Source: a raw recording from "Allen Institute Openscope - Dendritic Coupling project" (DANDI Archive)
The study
Awake head-fixed mice, free to run on a wheel, are habituated to Gabor-patch sequences and natural movies whose patterns are violated in later sessions. A dual-beam two-photon mesoscope records two depths of visual cortex at once, to test whether coupling between apical dendrites and somata depends on how well visual input matches predictions.
This movie: female mouse 655580 (Rbp4-Cre;Camk2a-tTA;Ai93, 109 days old), primary visual cortex, GCaMP6f in layer 5 pyramidal neurons (brighter when calcium rises). Left: nominal depth 17 µm, aimed at apical dendrites. Right: 345 µm, aimed at cell bodies. Bright cells may ghost at the same spot in the other panel. Screen: 'Touch of Evil' forward 0.7-9.7 s, 'worms' reversed 10.7-19.7 s, 'Touch of Evil' reversed 20.7-29.7 s, 'worms' reversed then forward 30.7-39.7 s, 'flower' reversed 40.7-49.7 s, with 1 s blanks between. Recorded running speed is 0 throughout. Clip 0-50.12 s, 160 frames, each averaging 3 raw frames (9.5 Hz), which blurs fast events. Motion-corrected and denoised by the authors; fixed contrast set separately per panel, gamma 0.7; trimmed and shrunk. Scale not recorded; view may be rotated or mirrored.
Question: which dendrites and cell bodies change brightness, when, and is there any relation to the movies or between the planes?

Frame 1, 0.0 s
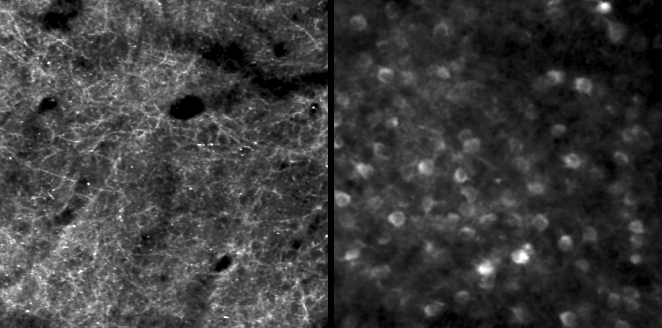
This is a slice through layer 5 pyramidal neurons of primary visual cortex at two points along their vertical axis. Their somata and basal dendrites collect mostly local and feedforward input, while a thick apical trunk climbs to layer 1 and branches into a tuft that receives much of the feedback from higher areas. In other work, back-propagating action potentials and dendritic calcium spikes link the two compartments; the experiment asks whether that link changes when visual input breaks a learned pattern. The calcium entering during spikes brightens GCaMP6f.

In the shallow plane, a dense mesh of thin processes and bright puncta fits interwoven tuft branches, some cut in cross-section, and the dark gaps are probably blood vessels. In the deep plane, many somata are dim rings, because GCaMP6f is largely kept out of the nucleus. This suggests low calcium in most of them, though resting brightness also varies with expression. Two neighbouring somata low in the field and one at the upper edge are much brighter; they may be firing or filled with indicator, and only later change can decide. The first movie clip has not begun, so this is a starting state. Tufts cannot be traced to their somata here.

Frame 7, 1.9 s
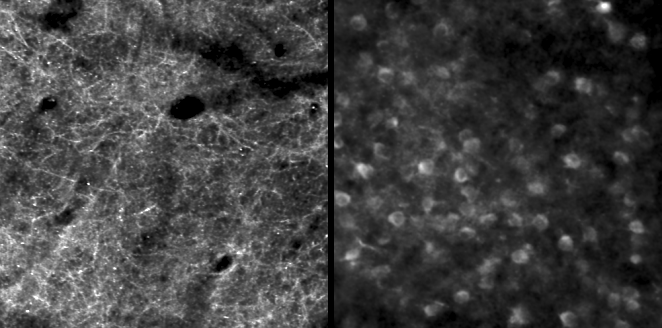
The two bright neighbouring somata were coming down from a burst of spikes, not permanently filled with indicator: their GCaMP6f signal falls steadily from the start and is near that of other cells by about 1.3 s. The fall begins before the clip starts, so the movie did not cause it, and its pace fits calcium clearance plus GCaMP6f unbinding. The bright soma at the upper edge barely changes, so heavy filling or sustained calcium remains possible there.

After clip onset, different neurons light up briefly in turn: one at the left edge near 0.9 s, another above it and one in the middle at 1.3 s, then a few others by 1.9 s, including one at the upper right. This looks like sparse firing, and one onset cannot separate a visual response from spontaneous activity.

In the tuft plane, a row of puncta dims within 0.3 s, and two separate short dendritic segments brighten together at 1.9 s. Both could belong to one tuft invaded by a larger event, or to two cells active together. Several somata rise in the same frame, so neither segment has a single obvious partner.

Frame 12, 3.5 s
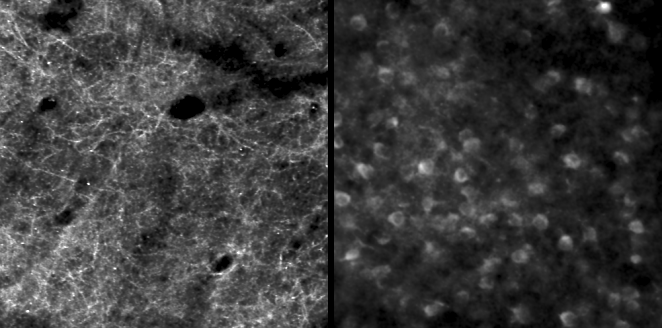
The tuft event turns out to be part of a wider, brief group event. The two tuft segments that lit up at 1.9 s stay bright at 2.2 s, then lose most of their calcium signal by 2.5 s, quick enough to fit a single brief event cleared at GCaMP6f speed.

In the deep plane, at least six scattered somata peak with them at 2.2 s: several near the lower edge, one at the upper right, one near the middle and one right of centre. Most have dimmed by 2.5-2.8 s. A thin process near the left edge also peaks around 2.2 s with the soma beside it, and fades more slowly, over about a second. It is probably that cell's dendrite. With so many somata active together, the overlap with the tuft event fits shared input to several cells about 1.5 s after clip onset; one coincidence without a traced trunk cannot show coupling.

By 3.5 s most transients have subsided although the clip continues, apart from a few tuft puncta that flicker at 2.8-3.2 s. The upper-edge soma stays bright, favouring indicator filling.

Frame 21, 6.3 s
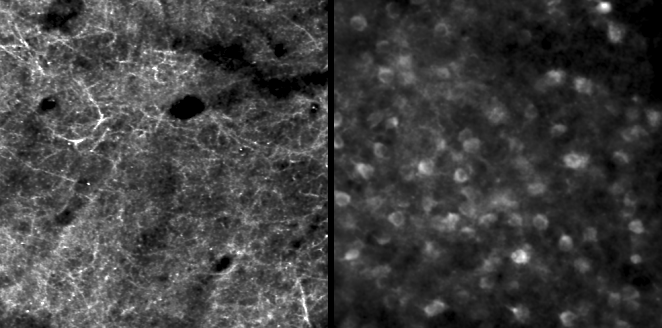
After about two quiet seconds, a sparse group of layer 5 neurons becomes active almost together, with calcium rising in both tufts and somata. Up to 5.7 s only isolated cells respond: one soma in the lower middle flares briefly at 4.4 s, as does one in the upper left, and another lower-middle soma starts rising at 5.4 s. By 6.3 s about ten scattered somata are bright, while most neighbours keep their dim rings. The strongest, low in the field, is one of the two that were bright at 0 s.

In the tuft plane, long branches in the upper left, one with a clear fork, and a separate branch at the lower right light up between 5.7 and 6.3 s. Filling along whole branches and across a fork suggests a regenerative event, such as back-propagating spikes or a dendritic calcium spike, rather than isolated synaptic input. Unchanged surroundings argue against tissue movement. The lower-right branch was also faintly bright at 0 s, so it has now been active twice with that low soma, a first candidate pair.

This is the best overlap between planes so far, but shared input could recruit different cells at each depth. It comes mid-clip, so a scene feature or an internal fluctuation could drive it; running is excluded.

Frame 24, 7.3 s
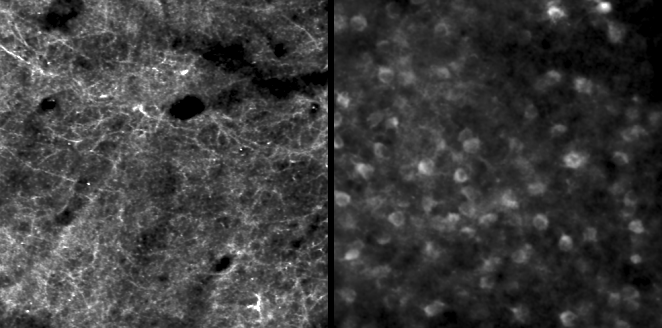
The group active at 6.3 s falls silent and other layer 5 neurons take over one after another, so this looks more like a relay of brief, sparse bursts than one sustained population response. Calcium in the forked tuft branch, the lower-right branch and the brightest low soma drops by 6.6 s and is near background by 6.9-7.3 s. The neighbouring upper-left tuft pieces run later: they are brightest at 6.6 s, in the same frame as a lower soma left of centre, and both have lost about half their signal or more by 6.9 s-7.3 s. That makes this soma a candidate partner for those pieces, seen once. A soma at the left edge, the one that fired near 0.9 s, peaks at 6.9 s.

The tuft plane is fairly quiet at 6.9 s, then at 7.3 s calcium jumps in a short branched segment low in the field, in pieces beside the large vessel and in a long process running in from the left edge. A soma near the upper edge lights up in the same frame. The separated tuft pieces could be parts of one tree cut by the imaging plane, or several cells. The left-edge soma peaks without a comparably strong tuft signal, so the planes do not simply mirror each other, though its tuft may lie outside this slice.

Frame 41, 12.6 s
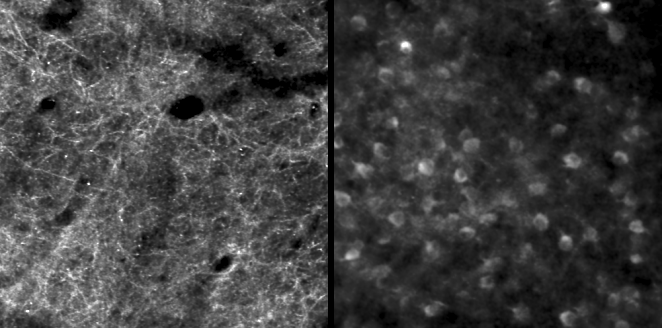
The local network stays mostly quiet as the first clip ends, with activity concentrated in a few layer 5 neurons. The tuft segments and upper soma active at 7.3 s have lost their extra calcium by 8.2 s, consistent with brief events, and a left-side soma fires alone at 8.5-8.8 s.

One soma near the right edge, a dim ring until 9.1 s, starts brightening at 9.8 s, is intensely bright at 10.1 s, near baseline at 10.7-11.0 s, bright again at 11.3-11.7 s and dim by 12.6 s. The full drop between peaks points to two separate spike bursts. The first falls in the blank and the second about 0.6-1 s into "worms", so the new clip cannot explain both. A soma in the upper left is bright from 12.0 to 12.9 s, alone.

In the tuft plane, a long thin process in the upper left of centre and a branch to its left brighten at 10.7 s, and are dim by 11.3 s. Three or four somata in the middle of the deep plane and a hazy strand joining two of them start at the same time and peak at 11.0 s, so this is a small group event at both depths within 0.3 s of clip onset. A fast visual response is possible, but the start is too close to the clip change to tell, and no single soma can be paired with the branches.

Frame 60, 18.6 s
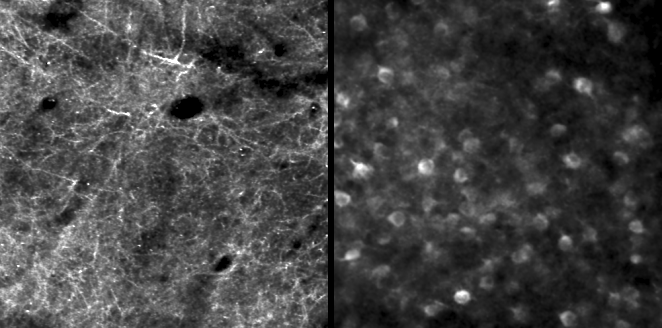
The "worms" clip brings two group events separated by sparse firing. From 13.2 s calcium rises at both depths, about 2.5-3.2 s after clip onset. By 13.9 s about nine somata are bright, most strongly one at the upper edge, one low and left, and two near the lower edge, while most others keep their dim rings. Tuft branches fill with them, mainly a curved and forked group in the upper left and winding pieces near the lower right. All are quiet by about 14.8 s. The lone upper-left soma of 12.6 s had already dimmed. Whole branches filling suggests regenerative events in a few tufts, and the many active somata suggest shared input.

At 15.8 s a lower-left soma and its attached process flare intensely, then decay over one to two seconds, as expected after a strong spike burst, and a left-edge soma follows at 16.1 s. No comparably strong tuft signal appears, though their tufts may lie outside this slice.

At 18.6 s calcium fills a thick, forked tuft branch near the large vessel and separate segments below it. A low soma, a left-edge soma with its dendrite and the upper-edge soma brighten too, while many neighbours barely change. Both group events fall well after clip onset, so a scene feature, shared input or an internal fluctuation is plausible, and coupling within one cell remains unproven.

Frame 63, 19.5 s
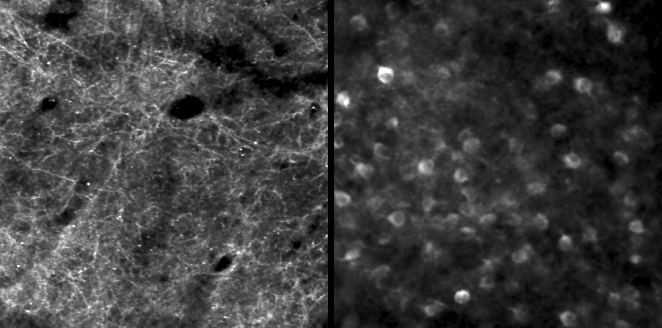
The tuft event ends within about half a second, and firing passes to other layer 5 neurons. Calcium in the forked branch and in the segments below it falls together: about two-thirds of the signal remains at 18.9 s, and by 19.2 s the lower segments are near background with the fork close behind. The left-edge soma with its attached dendrite follows almost the same course, down to about 60% at 18.9 s and near baseline by 19.5 s. This shared decay is what one cell's two compartments could show, but any two cells with brief bursts would look alike.

A second left-edge soma, higher up, fires at 18.6 s, dips at 18.9 s, then rises again at 19.2-19.5 s, so it bursts at least twice. One near the upper right peaks briefly at 19.2 s. The upper-left soma, only weakly raised at 18.6-18.9 s, jumps to intense brightness between 19.2 and 19.5 s, probably with a spike burst. No comparable tuft signal accompanies these later bursts, so strong somatic activity again lacks a visible partner in this tuft slice. These rises precede the clip's end at 19.7 s, so they are not offset responses.

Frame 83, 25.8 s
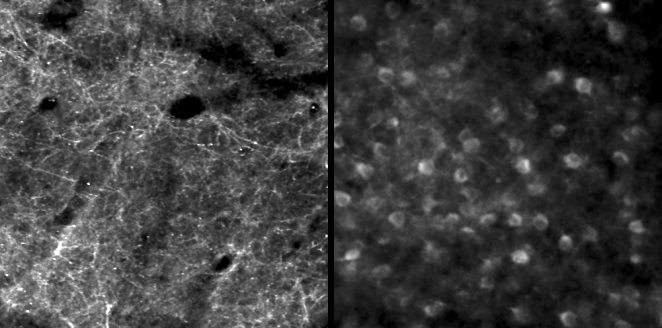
The "worms" ensemble falls silent, and the reversed "Touch of Evil" clip then recruits neurons already seen in the first clip. The bright upper-left, left-edge and low somata are mostly dim by 20.5 s. Tuft branches at the right edge light up in the blank at 20.2 s, and a long branch right of the large vessel fills at 20.8 s, within a frame or so of clip onset, with no strong somatic event.

At 22.1 s two somata near the lower edge, one at the upper right and one near the middle fire together. All four fired together at 2.2 s, about 1.5 s after the first clip began. The lower-left soma of 15.8 s bursts again at 23.6 s, and the lower-middle soma that flared at 4.4 s peaks at 24.6 s. Repeats at the same delay from onset point to visual drive, but the order is the original one, which true reversal should not preserve.

At 24.0-24.3 s calcium fills the same forked upper-left tuft branch as at 6.3 s, more strongly than before. Reversal brings back the 6.3 s scene near 24.1 s, so this branch could be following the scene, although one match may be chance. More somata, including one near the right edge, and right-sided tuft pieces follow at 24.9-25.2 s, and at 25.8 s tuft branches low in the field fill, suggesting new regenerative events.

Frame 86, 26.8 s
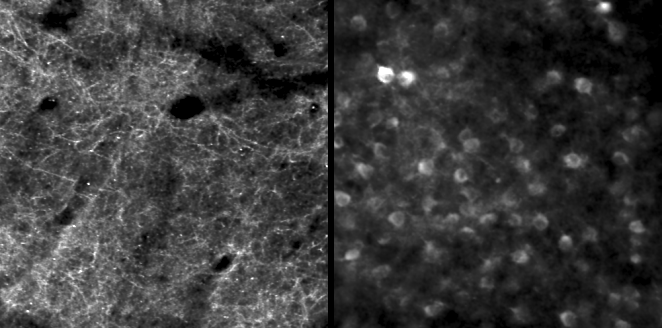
Firing passes between layer 5 neurons within a fraction of a second, including two neighbours that peak in turn. At 26.2 s a right-of-centre soma peaks together with a soma low in the field and one above the middle, and all lose most of their extra calcium by 26.8 s. The low and upper-middle cells were also in the 6.3 s group, so they fire about 5.6 s after onset in both "Touch of Evil" clips. In the upper-left pair, one soma starts rising at 26.2 s and is very bright at 26.5 s; the other jumps only at 26.8 s, as the first begins to fade. That lag shows separate bursts, perhaps from shared input with different thresholds.

In the tuft plane, the low branches fade by 26.5 s, while calcium briefly fills a branch beside the large vessel and a short segment near the right edge at 26.2 s. The same branch filled at 20.8 s with the right-of-centre soma silent, so their match here is probably coincidence. The upper-left bursts bring no comparable tuft signal.

The first upper-left soma is the cell that flared at 4.4 s, a scene that reversal replays near 26.0 s. It also fired at 25.2 s, however, so the scene alone does not explain its bursts.

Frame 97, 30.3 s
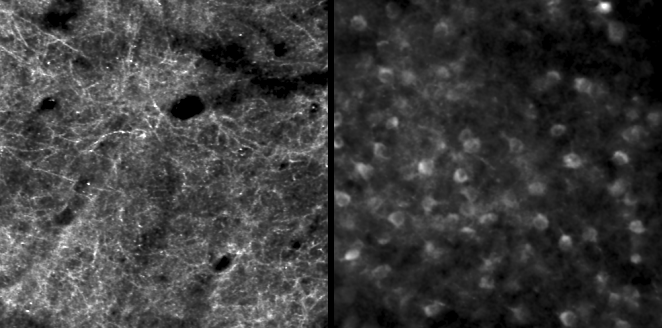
Layer 5 returns to sparse firing after the paired bursts, and then a tuft event begins in the blank. The two upper-left somata lose most of their extra calcium by 27.4 s and are dim rings again by about 28.1 s, so these were brief bursts. A right-edge soma peaks at 28.7 s, and another nearer the left edge flares at 28.7-29.0 s and is dim by 29.6 s, with no comparable tuft change. This left-side cell is the one that fired at 8.5-8.8 s, so it too repeats at the same delay, about 8 s after onset of each "Touch of Evil" clip. It is not one of the left-side cells active near 1.3 s, whose scene reversal brings back now. Its firing therefore follows time since onset rather than the reversed scene.

A soma near the right edge starts rising at 29.6 s, around the clip's end, and peaks at 29.9 s. The same cell fired after the first clip ended, so an offset-related response is possible.

A vertical tuft process lights up at 29.9 s, then at 30.3 s calcium fills a long curved tuft branch left of the large vessel. The right-edge soma is still raised and another near it is rising, so candidate partners exist. The event could be back-propagated, dendritic or spontaneous.

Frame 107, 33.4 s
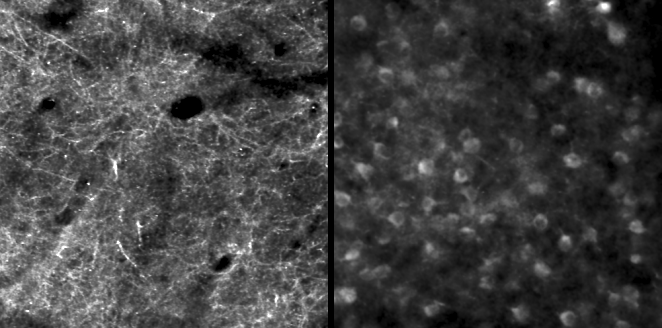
Layer 5 again passes from isolated firing to a group event, with calcium rising at both depths about 2.5 s into "worms". The curved tuft branch peaks at 30.6 s, with one soma at the upper right and one near the right edge, and is back near baseline by 30.9 s. One lower-middle soma flares at 31.2 s, 0.5 s after clip onset, and the right-edge soma fires at 31.5 s. A long upper-left tuft branch and a thin process near the upper edge then light up, and are quiet by 32.5 s; an upper-left soma flares alone at 32.8 s.

From 33.1 to 33.4 s calcium fills a thick tuft segment left of centre, separate branches below it and a piece near the upper edge. Somata brighten near the upper edge, at the upper right, in the lower middle and at the lower-left edge, suggesting shared recruitment rather than one neuron's coupling.

This clip opens with the same reversed playback as the one at 10.7 s, and some of the same cells fire about 20 s later: the right-edge soma (11.7 and 31.5 s), the upper-left soma (12.6 and 32.8 s) and the upper-edge soma (13.9 and 33.4 s). This supports a visual contribution, though most cells in the two group events differ. In other work, mouse V1 neurons answer repeated natural movies with sparse, precisely timed episodes (PMC8397750).

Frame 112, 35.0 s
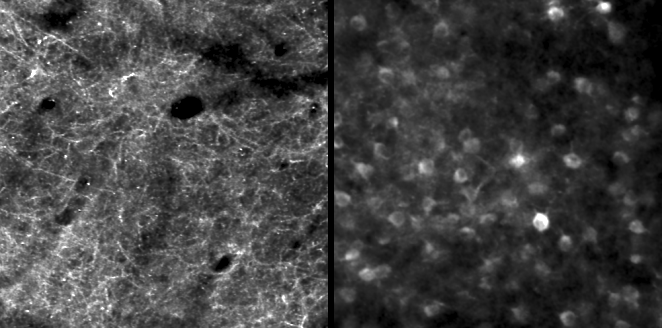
The group event breaks into a staggered sequence, with each neuron bursting on its own schedule. Calcium in the thick tuft segment and the branches below it is still high at 33.7 s, fades at 34.0 s and is near background by 34.4 s. A soma toward the right flares as that tuft event is ending, at 33.7 s, then decays over about a second. Two cells near the right edge follow in turn.

By 34.4 s a lower right-of-centre soma goes from dim ring to intensely bright and stays so through 35.0 s. This suggests continued firing, although display saturation could hide some decay. No comparable tuft signal appears at its onset. Tuft segments at the upper left and lower right corner light up only at 34.7 s, too late for back-propagation of its first spikes, which takes milliseconds.

A closer match in time comes next: a curved tuft branch left of the large vessel and a soma right of centre both start rising at 34.7 s and are brighter at 35.0 s. Without a connecting trunk, shared input explains this equally well.

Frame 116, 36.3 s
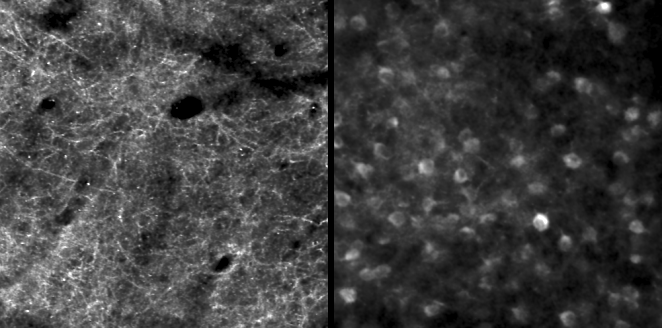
The bright lower right-of-centre neuron fires again rather than simply decaying. Its soma shows internal structure at 35.0 s, brightens to saturation at 35.3 s, stays near it at 35.6 s, then dims by 36.3 s. This renewed rise supports continued firing. A hazy patch at the same spot in the tuft plane is probably crosstalk from this soma, not its dendrite, and no branch stays lit as long.

The curved tuft branch and right-of-centre soma that rose together now separate in time: the branch loses most of its calcium by 35.3 s, while the soma fades over about a second. Faster dendritic clearance in one cell or two different cells would both explain this.

Activity then passes on: a lower-left soma, a short lower-left tuft segment and thin pieces at the left edge brighten at 35.3 s, and two right-edge somata at 35.6 s. The upper-edge soma also rises modestly at 35.3 s and fades over about 1.5 s, so it can still signal calcium. At 35.9 s another right-edge soma, one at the lower-left edge and a thin tuft process near the right edge rise together, so the process has several candidate partners.

If the clip reverses direction halfway, near 35.2 s, that switch falls inside a busy spell that began near 33 s. No sharp population jump marks it, so a response to the switch cannot be separated from ongoing activity.

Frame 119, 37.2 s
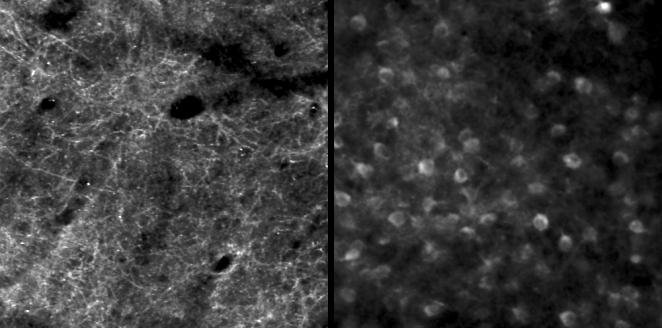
The group of neurons active around 36 s now falls quiet without a clear successor, and layer 5 spends about a second mostly clearing calcium although "worms" is still playing. The lower-left-edge soma loses much of its signal by 36.6 s and is dim by 36.9 s, and the right-edge somata fade over a similar period. The lower right-of-centre neuron declines step by step, regaining a visible ring by 37.2 s. Its slower return fits the larger calcium load left by its longer firing, with no sign of another burst. The thin tuft process near the right edge also returns to background, and no new branch lights up along its length.

If the clip turns round near 35.2 s, the scene shown during the 33.4 s group event returns near 37.0 s, yet neither depth repeats that event. This weakens a simple scene-locked explanation, although reversed motion, adaptation or uncertain alignment could also prevent a repeat.

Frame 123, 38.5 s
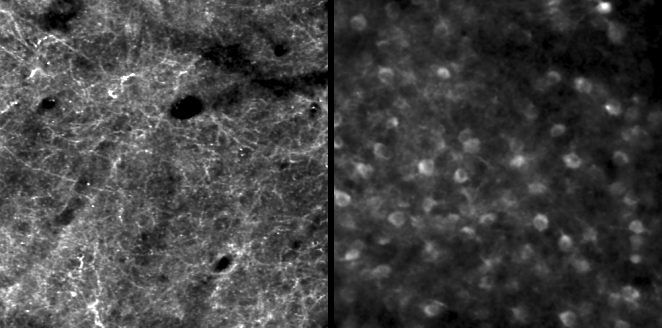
The quiet spell lasts about another second, then ends in a new group event that raises calcium at both depths almost at once. No tuft branch lights up through 38.1 s, but by 38.5 s calcium fills several separate segments: two at the upper left, one at the left edge, curved pieces left of the large vessel and a winding branch at the lower left. The upper-left, left-edge and curved pieces are the ones that lit together at 35.0 s, so they probably belong to one tuft, or to cells that share input; the winding branch was not active then. Surrounding processes barely change, which suggests regenerative events rather than diffuse input.

An upper-left-of-centre soma starts first, at 38.1 s. Somata near the right edge, right of centre, at the left edge and at the lower right rise with the tufts by 38.5 s. The right-of-centre soma is the cell that rose with the curved branch at 35.0 s, so this pair has now been active together twice. It is the best candidate so far for one neuron's two compartments, although other somata are active too and each frame's averaging hides which compartment led.

If the clip turns round near 35.2 s, this scene matches about 31.9 s, but the upper-left branch active then was a different one. Nothing here supports a scene-locked response.

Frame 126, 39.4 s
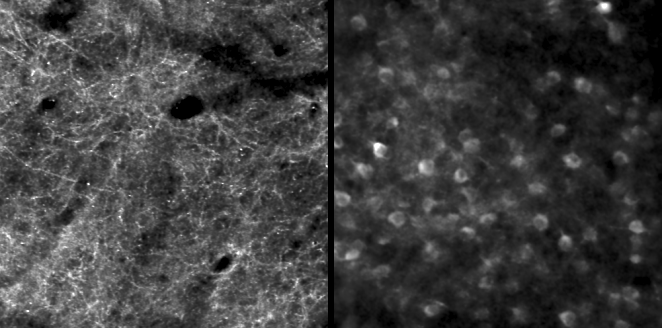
The group event is brief at both depths, and then a single neuron bursts without a visible tuft partner. Calcium in the upper-left and curved tuft segments is still high at 38.8 s, drops sharply by 39.1 s and is near background by 39.4 s. The right-of-centre soma peaks at 38.8 s and declines over the same period, as does the bright soma near the right edge. The upper-left-of-centre soma, which started first, is already fading at 38.8 s. Two somata therefore follow the tuft event closely, but with no visible trunk, shared recruitment explains that as well as coupling.

A left-side soma then jumps from a dim ring to intense brightness between 39.1 and 39.4 s, strongest in its cytoplasm, while the tuft plane stays quiet. This precedes the clip's end at 39.7 s, so it is not an offset response. If the clip turned round near 35.2 s, the scene from the lower-middle soma's 31.2 s flare returned near 39.2 s without a repeat, weakening simple scene-locking for that cell.

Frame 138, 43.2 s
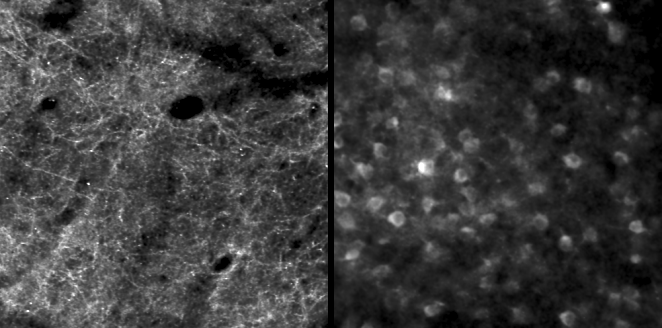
Layer 5 keeps handing activity from neuron to neuron through the blank and into "flower", with two brief tuft events. From 39.7 to 40.0 s calcium fills rows of puncta along thin processes right of centre and below the large vessel. A right-edge soma and its attached process flare only at 40.0 s, one frame after the puncta, so that soma's spikes probably did not start the event. A lower-middle soma rises more weakly. The beaded processes are dark again by 40.7 s, while the right-edge soma fades over more than a second. They could be thin tuft branches with active spines or varicosities, or axons with boutons.

Just as "flower" begins, the forked upper-left tuft branch of 6.3 and 24.3 s lights up again, weakly at 40.7 s and more at 41.0 s, then is dark by 41.6 s. This third event comes with a different clip, so "Touch of Evil" scenes cannot be its only trigger. No strong soma rises with it.

The left-side soma from 39.4 s stays bright through 40.7 s, so it probably fired more than once. A higher right-edge soma bursts by 41.3 s, then a lower-left one by 41.9 s. At 43.2 s a left-of-centre soma and an irregular upper-left one rise, without comparable tuft signals. Few cells follow clip onset at 40.7 s, giving no sign of a broad visual response.

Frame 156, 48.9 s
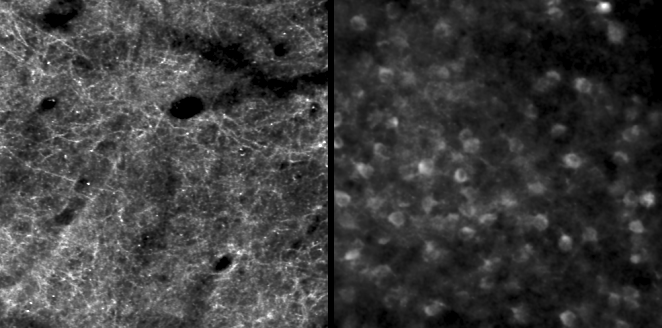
Layer 5 settles into some of its sparsest activity as "flower" plays, with single neurons bursting in turn. The irregular upper-left soma loses most of its extra calcium by 43.8 s, then bursts again at 44.5 s and is dim by 45.4 s, so it fired at least twice. The left-of-centre soma fades to a moderate level that it holds through 48.9 s, probably its resting brightness. Somata right of centre are slightly raised at 43.8-44.1 s, and one low in the field flares at 44.8-45.1 s and is dim by 46.0 s, as expected of a brief burst. At 47.0 s a hazy patch without a clear ring brightens below centre, probably a cell just out of focus or active neuropil. A right-edge soma is bright at 48.9 s.

In the tuft plane, a short branched piece at the left edge lights up at 44.8 s, as the low soma rises, and puncta left of the large vessel brighten faintly. Thin processes below the large vessel and near the right edge brighten weakly at 48.9 s with the right-edge soma. Between about 45.5 and 48.5 s no tuft branch fills. These weak overlaps do not show coupling, and "flower" produces no visible sustained or broad response.

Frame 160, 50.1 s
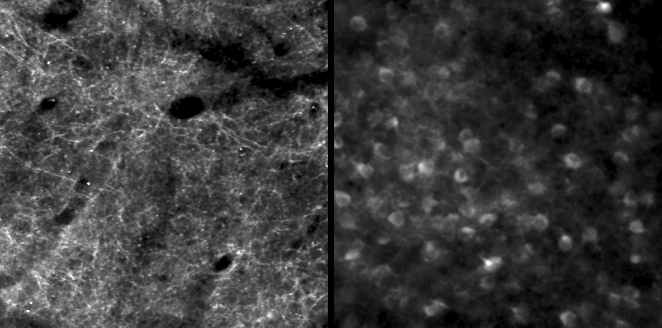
A layer 5 neuron in the lower middle fires a strong burst just before "flower" ends, within a small group event at both depths. Calcium in its soma starts rising at 49.2 s, fills the cell body and the base of an attached dendrite by 49.5 s, then falls through 50.1 s. The start precedes the clip's end at 49.7 s, so this is not an offset response. At 49.5 s a tuft segment left of the large vessel brightens, with weaker pieces near the lower left and right edges, and all are near background by 50.1 s. A second soma just above the bursting one and haze around it rise more weakly. With several candidate somata and no visible trunk, shared input explains the overlap as well as coupling.

The right-edge soma clears its calcium by 50.1 s as its neighbour rises briefly at 49.8 s, and a cell left of centre is brighter at the end. Across the recording, sparse bursts and group events occur during clips and blanks. Several somata nevertheless fired at the same delay in both "Touch of Evil" clips and in both "worms" openings, which points to some visual drive. Coupling between individual tufts and somata is not established.

